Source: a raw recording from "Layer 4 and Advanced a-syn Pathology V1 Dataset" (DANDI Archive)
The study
Alpha-synuclein preformed fibrils, which seed Lewy-like aggregates, were injected into mouse primary visual cortex (V1). Neuronal calcium was then imaged in vivo to follow layer 4 activity 3-6 months after injection and, in another mouse line, activity at an advanced stage of pathology.

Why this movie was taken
It is one of many runs, not chosen for its content. It shows live Scnn1a-Cre:GCaMP8s mouse 1998, 5 months after injection; whether it received fibrils or was a control is not stated. GCaMP8s, mainly in layer 4 excitatory neurons, brightens when they fire; it does not label aggregates. The run is labelled DG, read as drifting gratings; stimulus times are not stored. Left: two-photon fluorescence, fixed contrast. Right: same field, dF/F against each pixel's 30th percentile in this clip, 0% (black) to +145% (white); fine speckle is noise and embossed edges are tissue motion. Raw rate 10 Hz, four frames averaged: 150 frames, 0.4 s apart, 0-59.6 s in clip time (raw frames 184-783 of 1500). Frames are rigidly aligned and smoothed; focus changes and bleaching are not corrected. Scale unknown; view may be rotated or mirrored.

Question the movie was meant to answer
Which cells change in fluorescence during the visual stimulation run, when, and are the changes shared or independent?

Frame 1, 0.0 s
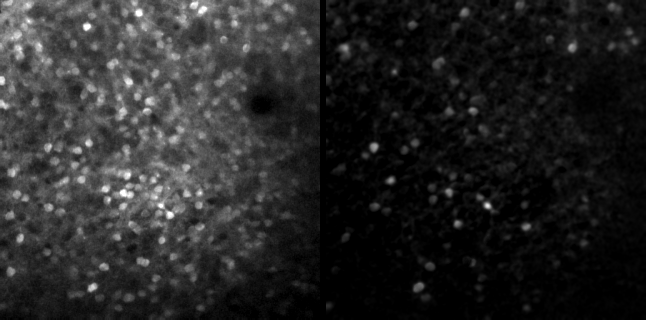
These are mainly layer 4 excitatory neurons of mouse visual cortex, the main cortical recipients of visual input relayed through the thalamus. Their packed cell bodies sit in a haze of dendrites and axons, and a dark round gap is probably a blood vessel, which carries no indicator. When a neuron spikes, calcium enters through voltage-gated channels and binds GCaMP8s, which brightens within tens of milliseconds and dims more slowly as calcium is cleared. Each 0.4 s frame therefore reports recent firing, not single spikes.

In other mouse V1 work, drifting gratings drive neurons according to preferred orientation and direction, and differently tuned cells are intermingled. The run asks whether these cells fire together or separately. Alpha-synuclein aggregates could disturb that activity, but they are unlabelled here and this mouse's treatment is unknown.

As the clip opens, activity is sparse: a few dozen scattered somata exceed their own baselines, most only moderately, while many cells bright in raw fluorescence are near baseline, so raw brightness partly reflects expression level. One neuron in the dense central-lower cluster stands out, with a fainter active soma beside it. The surrounding neuropil is nearly quiet, arguing against a strong population-wide response now. Whether these cells are rising or decaying cannot yet be told.

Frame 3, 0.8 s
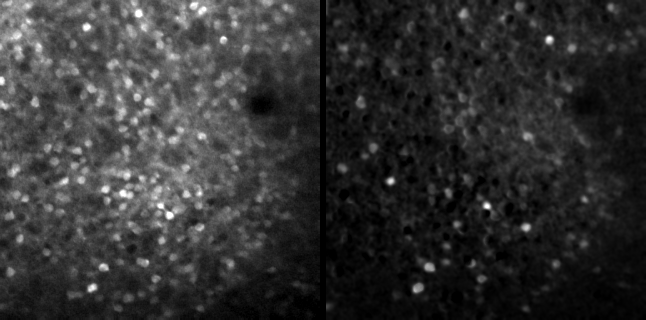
The layer 4 neurons and their shared neuropil now rise together, although each cell climbs by its own amount. Somata more than 50% above baseline increase from about 8 to 22 in 0.8 s. One soma near the upper edge of the vessel side climbs through both 0.4 s steps, from about 34% to 123%, as expected if a burst of spikes keeps calcium entering faster than it is cleared. Its already active neighbour holds level, and a few left and central somata dim slightly, probably as calcium is pumped out after earlier firing. The standout neuron in the central-lower cluster and several lower cells keep brightening, suggesting continued firing.

The neuropil, quiet at first, brightens by about 18% overall and by nearly 30% between the field centre and the vessel. That could be shared input activating many dendrites and axons, perhaps a grating response, though stimulus timing is unknown; gratings strongly drive neuropil in layer 2/3 of mouse V1 (PMC5519560). Most of the dark soma-sized holes are cells that stay at their own baseline while the neuropil around them rises, but a quarter lose raw signal, so a slight focus shift may contribute and faint new somata are less secure than the stepwise riser.

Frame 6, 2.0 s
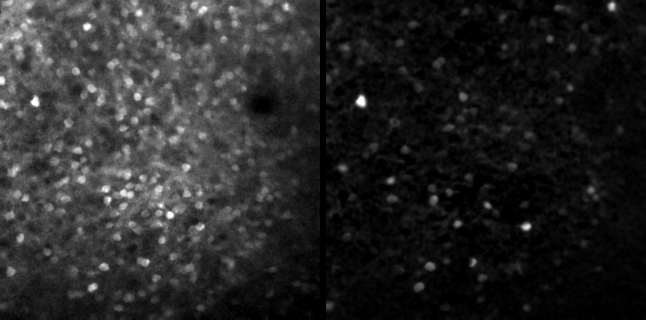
The layer 4 cells hand activity from one to another while their shared neuropil signal subsides. A left-side neuron, only modestly active before, jumps by 1.2 s and stays at the top of the display range through 2.0 s, which suggests a strong burst or continued firing. Another at the top edge beyond the vessel rises later, mostly after 1.2 s. Meanwhile the earlier upper-edge riser fades over about a second, probably as calcium is cleared after its burst ended. The central-lower standout fades too, so its firing was not sustained, while a lower neuron stays high throughout. Such staggered timing favours independent activity, perhaps from different tuning.

The neuropil falls to near baseline by 2.0 s. Most soma-sized holes vanish by 1.2 s, supporting a brief tissue or focus shift, but the patch between centre and vessel outlasts them, so part of it was probably a real, transient activation of local dendrites and axons. Whether a grating ended is unknown.

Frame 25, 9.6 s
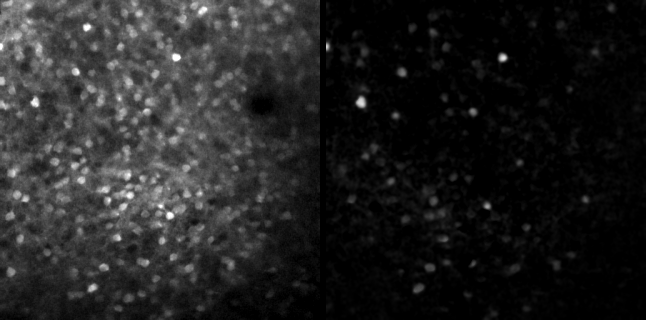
The layer 4 neurons now show a partly shared rhythm: a scattered subset is active together, falls nearly silent, then partly returns, while other cells follow their own timing. The neuropil swells across the field to about 19% at 2.8 s and is back to baseline by 3.6 s, when the left-side neuron is almost alone in staying bright. By 4.4 s a central neuron, one in the central-lower cluster and several others have joined it. They weaken by 5.6 s and almost all sit near baseline at 7.2 s, then a smaller set, including the left-side neuron and the cluster cell, is back by 8.4 s and persists at 9.6 s. This qualifies the earlier reading of staggered, independent timing.

A common pause in visual drive, such as a gap between gratings, or a change in arousal could explain the lull. Focus loss alone is less likely, since raw somata stay sharp and a lower neuron on the vessel side, strongly active at 4.4–5.6 s, is still decaying through it.

That neuron does not rejoin, whereas an upper-central neuron becomes strongly active only from 8.4 s, perhaps reflecting different tuning. The mesh-like neuropil at 8.4 s is probably tissue motion, as it vanishes by 9.6 s while the somata remain bright.

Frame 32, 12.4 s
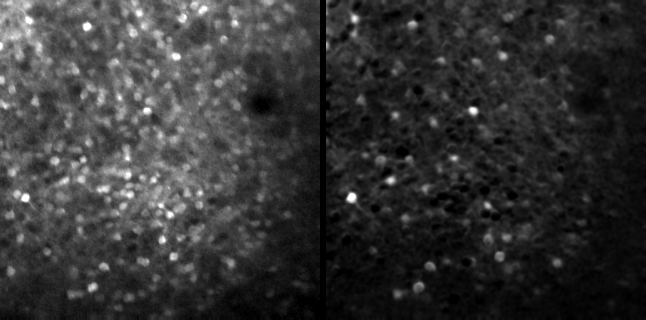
The layer 4 neurons again pass activity from one to another, with the group of responders seen at 9.6 s breaking up around another shared lull. The neuropil swells at 10.4 s, most in the lower tissue, then falls to its floor by 11.2 s with few somata still bright. The left-side neuron dims steadily to a weak signal by 11.2 s, as expected when firing stops and calcium is cleared. The upper-central neuron stays strong through 10.4 s and then declines more slowly, so its firing probably tapered off. The central neuron instead brightens in steps at 10.8 s and 12.4 s, while a lower cell is up only around 10.4–10.8 s. Two left-central cells close to each other rise together at 11.6–12.0 s, possibly through similar tuning or shared input. This favours partly overlapping drives over one population rhythm.

A lower-left neuron climbs at 12.0 s and becomes one of the two strongest by 12.4 s. Its rise precedes the mesh and soma-sized holes at 12.4 s, so firing is likely. Raw somata are slightly blurred in that frame, so motion may add to the pattern, but nearly all tissue rises, by about 20%, and the rise had begun by 12.0 s, so shared input is likely to be part of it.

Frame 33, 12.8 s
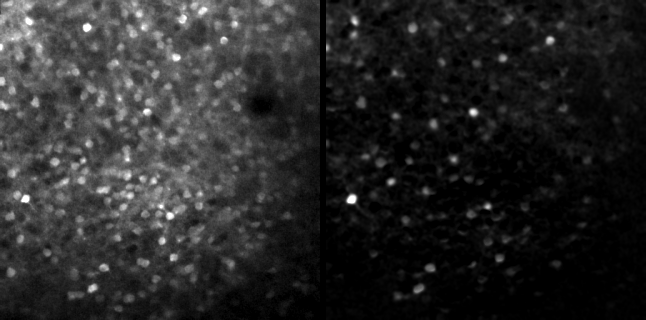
The lower-left and central neurons remain the strongest responders while the broad neuropil glow collapses, so their signals are real firing and not spill-over from surrounding tissue. The neuropil falls from about 21% to 8% above baseline within 0.4 s. The raw somata look a little crisper, but their contrast against the surrounding tissue does not recover, so a return of focus does not explain the collapse. Withdrawal of shared input with fast calcium clearance in thin processes is the likelier main cause, with some motion added, perhaps from animal movement.

One upper neuron on the vessel side brightens clearly, while another active upper-central soma changes little and several left-central cells weaken. The first probably fired more, although a small plane change may have added to the gain. Most other responders hold or dim slightly, consistent with separate schedules. Crescent-shaped edges persist among lower cells, so small changes there remain uncertain.

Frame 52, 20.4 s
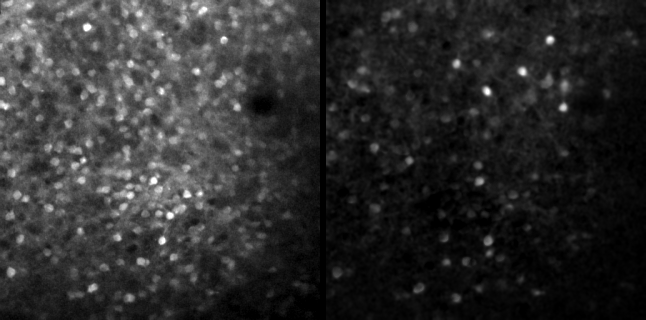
The layer 4 neurons keep handing activity between different subsets, with another shared lull before a largely new group appears. The lower-left neuron stays strong through 14.0 s, then dims by 15.2 s and is weak by 16.8 s, consistent with firing ending and calcium being cleared. A central-lower neuron peaks at 14.0–15.2 s, then fades. The central neuron fades too but returns by 16.8 s, so it probably fired a second burst. A neuron beside the vessel is strongly up by 16.8 s and outlasts the rest, while two neighbouring pairs in the central-lower cluster are clearly active at 18.0 s, possibly through shared input or tuning.

At 19.2 s most responders weaken and the neuropil darkens while raw somata stay sharp, favouring reduced shared drive over defocus. By 20.4 s several upper neurons are strongly active as the vessel-side cell declines, perhaps because a new grating recruits differently tuned cells. The neuropil mesh and soma-sized holes at 15.2 s probably reflect motion.

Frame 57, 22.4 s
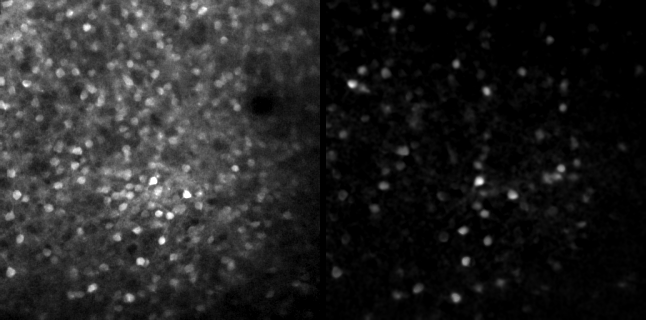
A new subset of layer 4 neurons takes over from the upper group, and a strong, brief neuropil surge accompanies the handover. At 20.8 s the neuropil reaches about 23% above baseline, most in the upper tissue and between centre and vessel and least in the lower tissue. In that same 0.4 s step a left-edge pair, an upper-left neuron, a lower neuron and a cluster beyond the centre, below the vessel, brighten together. Raw somata stay sharp, so shared input reaching many dendrites and axons is plausible, perhaps a new grating; scattered dark holes mean motion may add to it. The neuropil largely falls back by 21.2 s and is near baseline by 22.4 s.

The recruits then diverge. The lower neuron peaks at 21.2–21.6 s and fades, while two neurons in the central-lower cluster strengthen only from 22.0 s, one becoming the strongest by 22.4 s. Most upper cells decline steadily, as expected from calcium clearance, but one rebounds at 21.6–22.0 s, probably from renewed firing. A shared onset with separate time courses suggests common drive filtered by individual tuning.

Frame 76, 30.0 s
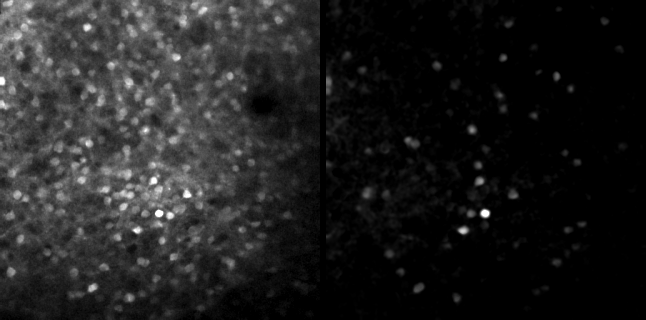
The layer 4 neurons fall into a lull, switch on together, fall quiet again, and then restart in only a few cells. By 23.2 s the neuropil is at its floor and almost every soma has dimmed, including the left-edge pair. At 24.0 s a scattered group jumps within one 0.4 s step: a neuron at the lower margin of the central-lower cluster, a left-central cell, a lower vessel-side cell and an upper one. So close an onset favours a common input. A top-edge neuron joins later, at 24.8 s. Most weaken by 26.4 s, but the lower-margin neuron stays strong, so its firing probably lasted longer. By 27.6 s nearly all cells are near baseline while raw somata remain sharp, which again favours reduced shared drive over defocus.

At 28.8 s two adjacent neurons in the cluster are intensely active with little neuropil response, suggesting selective tuning or local shared input. They then separate: one dims sharply by 30.0 s, consistent with calcium clearance, while the other stays at the top of the range. The lower-margin neuron brightens again, probably with a second burst. Neighbours can thus share an onset without sharing duration.

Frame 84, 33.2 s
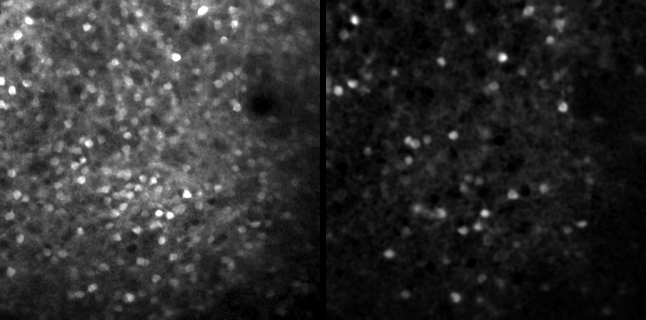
The layer 4 neurons pass through another shared lull, then a mostly different subset switches on in stages. The scattered group from 30.0 s is fading at 30.4 s and nearly gone by 31.2 s, as expected when firing falls and calcium is cleared. The intensely active cluster neuron dims but never reaches baseline, then brightens again by 32.8 s, probably from renewed firing.

An upper-left neuron leads the restart, rising at 31.6 s and staying strong. An upper-central neuron builds more gradually to 33.2 s, a left-edge pair is clearly active by 32.8 s, and a neuron beside the vessel rises mainly in the last 0.4 s. New visual drive reaching differently tuned cells could explain this sequence.

The neuropil brightens first in upper tissue, then broadly by 33.2 s. Sharp raw somata make shared input to dendrites and axons plausible, but dark soma-sized holes mean a slight shift may contribute.

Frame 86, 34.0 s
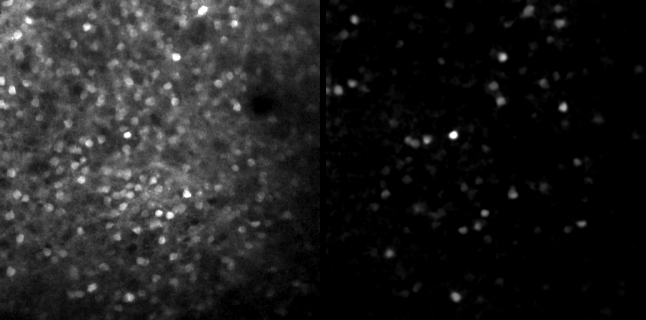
The population surge ends abruptly while a few layer 4 neurons keep firing or begin to fire. A central neuron, moderately active at 33.2 s, jumps to the top of the range by 33.6 s and stays there at 34.0 s, as expected from a strong burst or continued spiking. An upper-central neuron appears at 33.6 s and holds as the neuropil falls, so its firing is probably genuine. A left-central cell strengthens while the adjacent pair fades, so close neighbours again follow separate schedules.

The upper-left, upper-central and vessel-side responders peaked earlier and now decline by different amounts, consistent with reduced firing and calcium clearance. The neuropil persists at 33.6 s, then collapses across the field by 34.0 s with raw somata still sharp. Withdrawal of shared input is plausible, but so speedy a fall could include a small shift; the dark holes' disappearance cannot decide this, because their surroundings have also dropped to the display floor.

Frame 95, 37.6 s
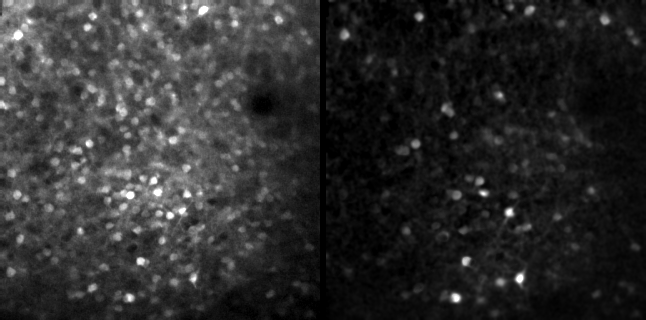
The layer 4 network drops into a brief lull, then a largely new, mostly lower subset of neurons comes on in stages. At 34.4 s the neuropil and most responders fall further with raw somata still sharp, strengthening the case for withdrawn shared drive. Only the central neuron stays near the top of the range, then fades to weak by 36.0 s, as expected when firing ends and calcium is cleared. Blurred somata and dark holes at 35.2 s probably reflect a tissue shift, but two neighbouring lower neurons and a central-lower cluster cell that appear then are still up at 35.6 s in sharp tissue, so they probably fired.

The cluster cell peaks around 36.4 s and declines, while its immediate neighbour is clearest at 36.8 s. A cell just beyond the cluster emerges at 36.4 s and strengthens to 37.6 s, as one of the lower pair climbs again from 36.8 s. Both show fine processes, probably proximal dendrites in the imaging plane, where back-propagating spikes could also raise calcium. Another cluster cell joins by 37.6 s, as does an upper-left neuron. Neuropil at 37.6 s rises most in the lower tissue around these cells, about 26% against 9% in upper tissue, suggesting input local to that region, but most recruits rose before it.

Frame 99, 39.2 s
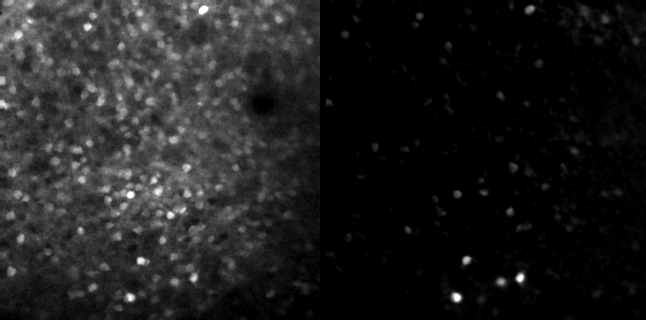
The layer 4 population enters another lull, but a small group of lower neurons keeps its calcium high. Most upper, central and cluster cells fade over 38.0–38.8 s and the neuropil sinks to the display floor by 39.2 s with many raw somata still distinct, consistent with withdrawn shared drive and calcium clearance. Three lower neurons stay strong throughout and a fourth, beside one of them, holds or strengthens slightly. Calcium that stays high while others clear suggests continued firing, perhaps from shared tuning or local input, although slower clearance cannot be excluded.

The neuron just beyond the cluster drops sharply by 38.0 s and then declines slowly. Its fine process disappears in that same step, so a slight plane shift probably exaggerated the first drop. A nearby pair brightens briefly at 38.0 s, but the mesh and dark holes at 38.0–38.8 s point to tissue motion, leaving that change uncertain.

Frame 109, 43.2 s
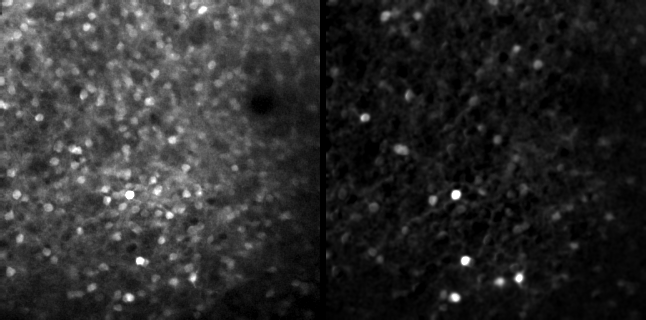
The layer 4 network restarts in small, staggered groups while the four lower neurons stay active throughout. At 39.6 s all four brighten again in the same 0.4 s step, from about 75–130% to at least 133–145%, together with the neuropil of the lower tissue, while upper tissue hardly responds. Residual calcium from one burst would keep falling, so this argues against slow clearance and favours renewed firing to an input shared within that region, though what drives it is unknown.

Around them, a pair on the vessel side of the cluster switches on at 39.6 s, is strong to 40.4 s and then fades. An upper-left neuron climbs from 39.6 to 40.4 s, holds to 41.6 s and decays, consistent with a brief bout of firing. A few left-central neighbours become modestly active by 41.2 s. The central-lower cluster neuron weakens, then climbs from 41.6 s to become one of the strongest by 43.2 s, probably with renewed firing, and a separate left neuron switches on only at 43.2 s.

Neuropil stays raised mainly along the lower tissue at 40.0–40.4 s, again pointing to regional input. Embossed edges at 42.0–42.4 s and dark holes at 43.2 s indicate tissue shifts, so the later, broader neuropil rise is weaker evidence for shared drive.

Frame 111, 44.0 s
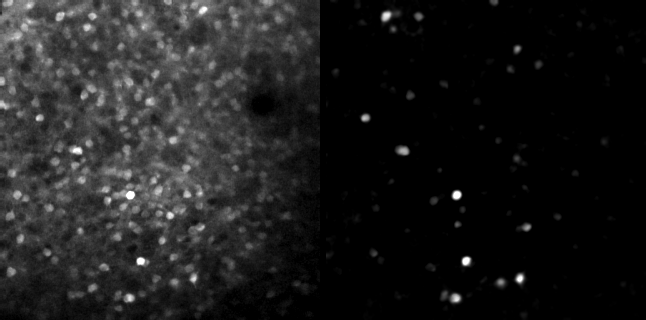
The shared neuropil signal drops out while a selected set of layer 4 neurons keeps its calcium high, so these cells' signals are not simply glow from surrounding tissue. The central-lower cluster neuron stays at the top of the range. Three of the four lower neurons also remain strong, but the fourth dims by 44.0 s, so even this persistent group is beginning to diverge.

A cell on the vessel side beyond the cluster and a fainter one beneath the strongest cluster neuron come on at 43.6 s. Both outlast the tissue mesh but weaken by 44.0 s, fitting brief firing followed by calcium clearance. The upper-left neuron climbs through both steps, while a cluster neighbour fades steadily.

The neuropil, still meshed at 43.6 s, falls by about 20% of its baseline within 0.4 s, in every region, and reaches the display floor by 44.0 s. Somata do not sharpen as it falls, so a return from a tissue shift is not needed to explain it, and withdrawn shared drive is the likelier cause.

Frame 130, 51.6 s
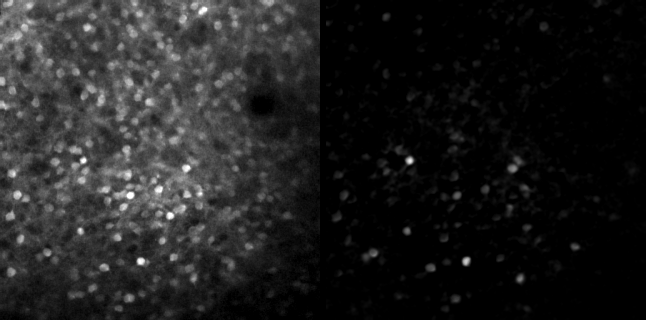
The layer 4 network passes through two brief neuropil surges, then settles into a sparse, weaker state as three of the four persistent lower neurons lose calcium. Of these, one dims by 45.2 s, another is faint by 48.0 s and a third declines gradually. The strongest holds near the top of the range to 49.6 s and then eases, but at 51.6 s it is still about 90% above baseline, so their shared firing ended on separate schedules and in one cell had not ended. The central-lower cluster neuron also drops by 46.4 s and decays over seconds, too slowly for clearance after a single burst, so its firing probably tapered.

New cells join one at a time: a lower-left-central neuron by 46.4 s, one on the vessel side of the cluster at 47.6–48.0 s, and another in the cluster at 49.2 s. A neuron directly below the faded left-central pair flashes at 47.6 s and fires more strongly at 51.6 s.

The surges peak at 45.6 and 49.2 s, two to three times larger in lower than in upper tissue, with raw somata fairly sharp, making input shared within that region plausible; between and after them, at 47.2, 48.4 and 50.8 s, the neuropil falls to its floor. Embossed edges at 46.4 and 50.4–51.6 s suggest slight motion, so faint changes then are uncertain.

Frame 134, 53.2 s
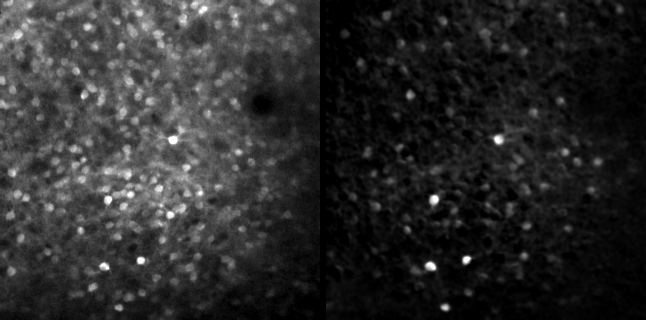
The layer 4 network leaves its sparse state as a new subset switches on in stages and the previous responders fade. The neuron below the left-central pair dims by 52.0 s and is lost among weak signals by 52.4 s, so its firing was probably brief. A lower neuron already active brightens at 52.4 s and strengthens to 53.2 s, while its neighbour stays high and a cell near the lower edge switches on at 52.4 s and persists. A neuron in the central-lower cluster jumps at 52.8 s.

A central neuron follows, faint at 52.8 s and at the top of the range by 53.2 s, as a strong burst would produce. The fine process running from it toward the vessel side is probably a proximal dendrite. The adjacent pair beneath it fades over the same steps, so close neighbours again diverge.

Neuropil brightens broadly at 53.2 s along with several vessel-side cells, consistent with renewed shared input, but embossed edges and dark holes from 52.4 s mean motion probably contributes.

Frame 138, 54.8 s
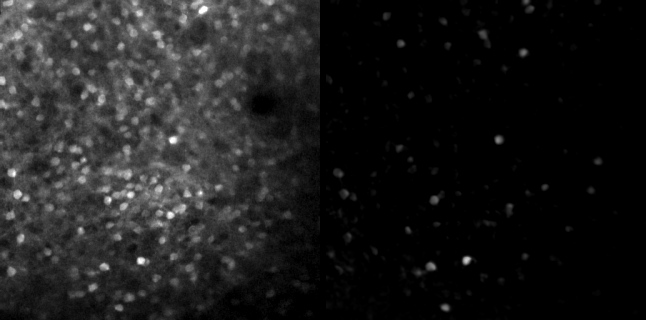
The layer 4 neurons fire another staggered round of bursts, then most lose calcium together as shared drive apparently withdraws. At 53.6 s, an upper neuron on the vessel side and another beyond the central-lower cluster jump sharply while the central neuron stays at the top of the range. The neuropil glow outlasts most of the embossing seen at 53.2 s, which strengthens the case for real shared input, although a few dark holes remain. By 54.0 s it has largely collapsed, with raw somata still distinct.

The cells then decay at different rates. The one beyond the cluster is faint by 54.8 s, whereas the upper and central neurons dim more gradually, so their firing may have tapered or their calcium loads were larger. The central neuron's process disappears before its soma fades, perhaps through faster dendritic clearance or a slight plane shift. One lower neuron remains strongest, probably still firing. A left-edge pair emerges by 54.8 s against quiet neuropil, suggesting selective recruitment during the lull.

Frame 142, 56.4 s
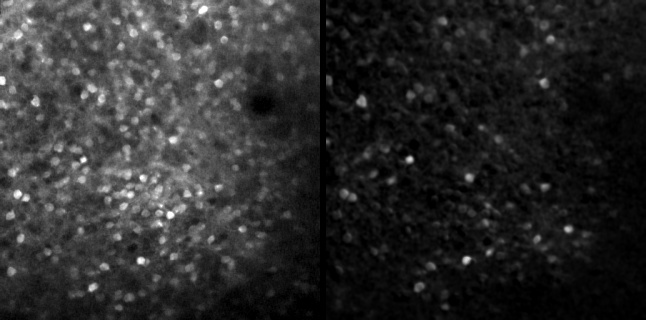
The layer 4 network ends its lull with another staggered restart, led by a few cells before the neuropil joins. A left-central neuron, faint at 55.2 s, brightens at 55.6 s against still quiet neuropil, reaches the top of its rise at 56.0 s and dims slightly by 56.4 s, consistent with a burst that has begun to subside. A left neuron and one beside the vessel follow mainly at 56.0 s. A central-lower cluster cell and a lower vessel-side neuron come on chiefly at 56.4 s. Onsets spread over about a second suggest common drive reaching differently tuned cells.

The central and upper vessel-side neurons dim to 55.6–56.0 s and then rise no more than the neuropil around them, so the new drive does not visibly re-engage them, whereas the left-edge pair and strong lower neuron persist.

Neuropil brightens broadly at 56.0 s and stays up. Distinct raw somata make shared input plausible, but embossing and dark holes suggest motion contributes, leaving fainter recruits uncertain.

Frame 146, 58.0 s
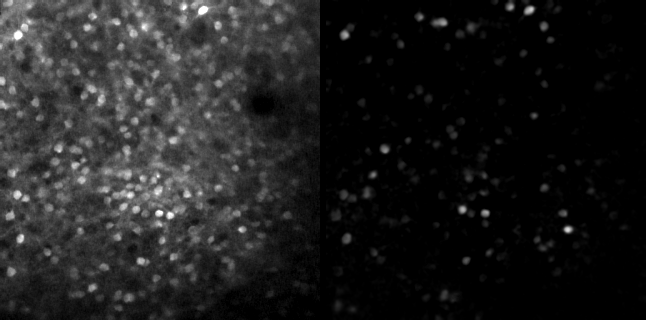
The layer 4 network hands activity from the restart group to a mainly upper set of neurons, then most signals fall together as the neuropil collapses. Cells near the top edge on the vessel side rise at 56.8 s. Other top-edge and upper-left neurons are clear by 57.2 s and still elevated, though dimmer, at 58.0 s. Meanwhile the left-central neuron fades over 56.8–57.2 s, and the left-edge pair and strong lower neuron weaken, as expected when firing stops and calcium is cleared. The lower vessel-side neuron stays strong throughout, suggesting continued firing.

At 57.2 s dark soma-sized holes appear and central somata blur, so a focus shift probably contributes to the neuropil glow. One cluster neuron peaks in that frame, but its rise began at 56.8 s and it remains visible after refocusing, making real firing likely; its neighbour emerges at 57.6 s. The somata are sharp again by 57.6 s, while the neuropil goes on falling to the display floor at 58.0 s, so withdrawn shared drive, more than recovery from the shift, explains this last drop.

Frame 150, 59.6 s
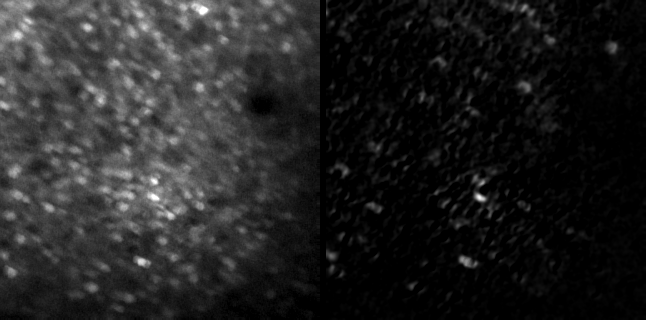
The layer 4 network goes through a short lull, then begins another selective restart that motion obscures as the clip ends. Upper and cluster responders dim by 58.4 s, and the lower vessel-side neuron fades steadily to 59.2 s, so its sustained firing has probably ended and calcium is being cleared.

Neuropil rises weakly at 58.8 s and further at 59.2 s. At 59.2 s two neighbouring cluster neurons jump, one to the top of the range, while a lower neuron strengthens and others at the left edge and beyond the vessel come on. Mostly distinct raw somata make renewed shared drive plausible, although a dark hole between the cluster pair suggests a slight shift may exaggerate their rise.

At 59.6 s somata smear in one direction, probably from animal movement. The brighter cluster neuron, the lower neuron and the cell beyond the vessel remain recognizable, supporting real firing, but the apparent neuropil drop and fainter changes cannot be interpreted.

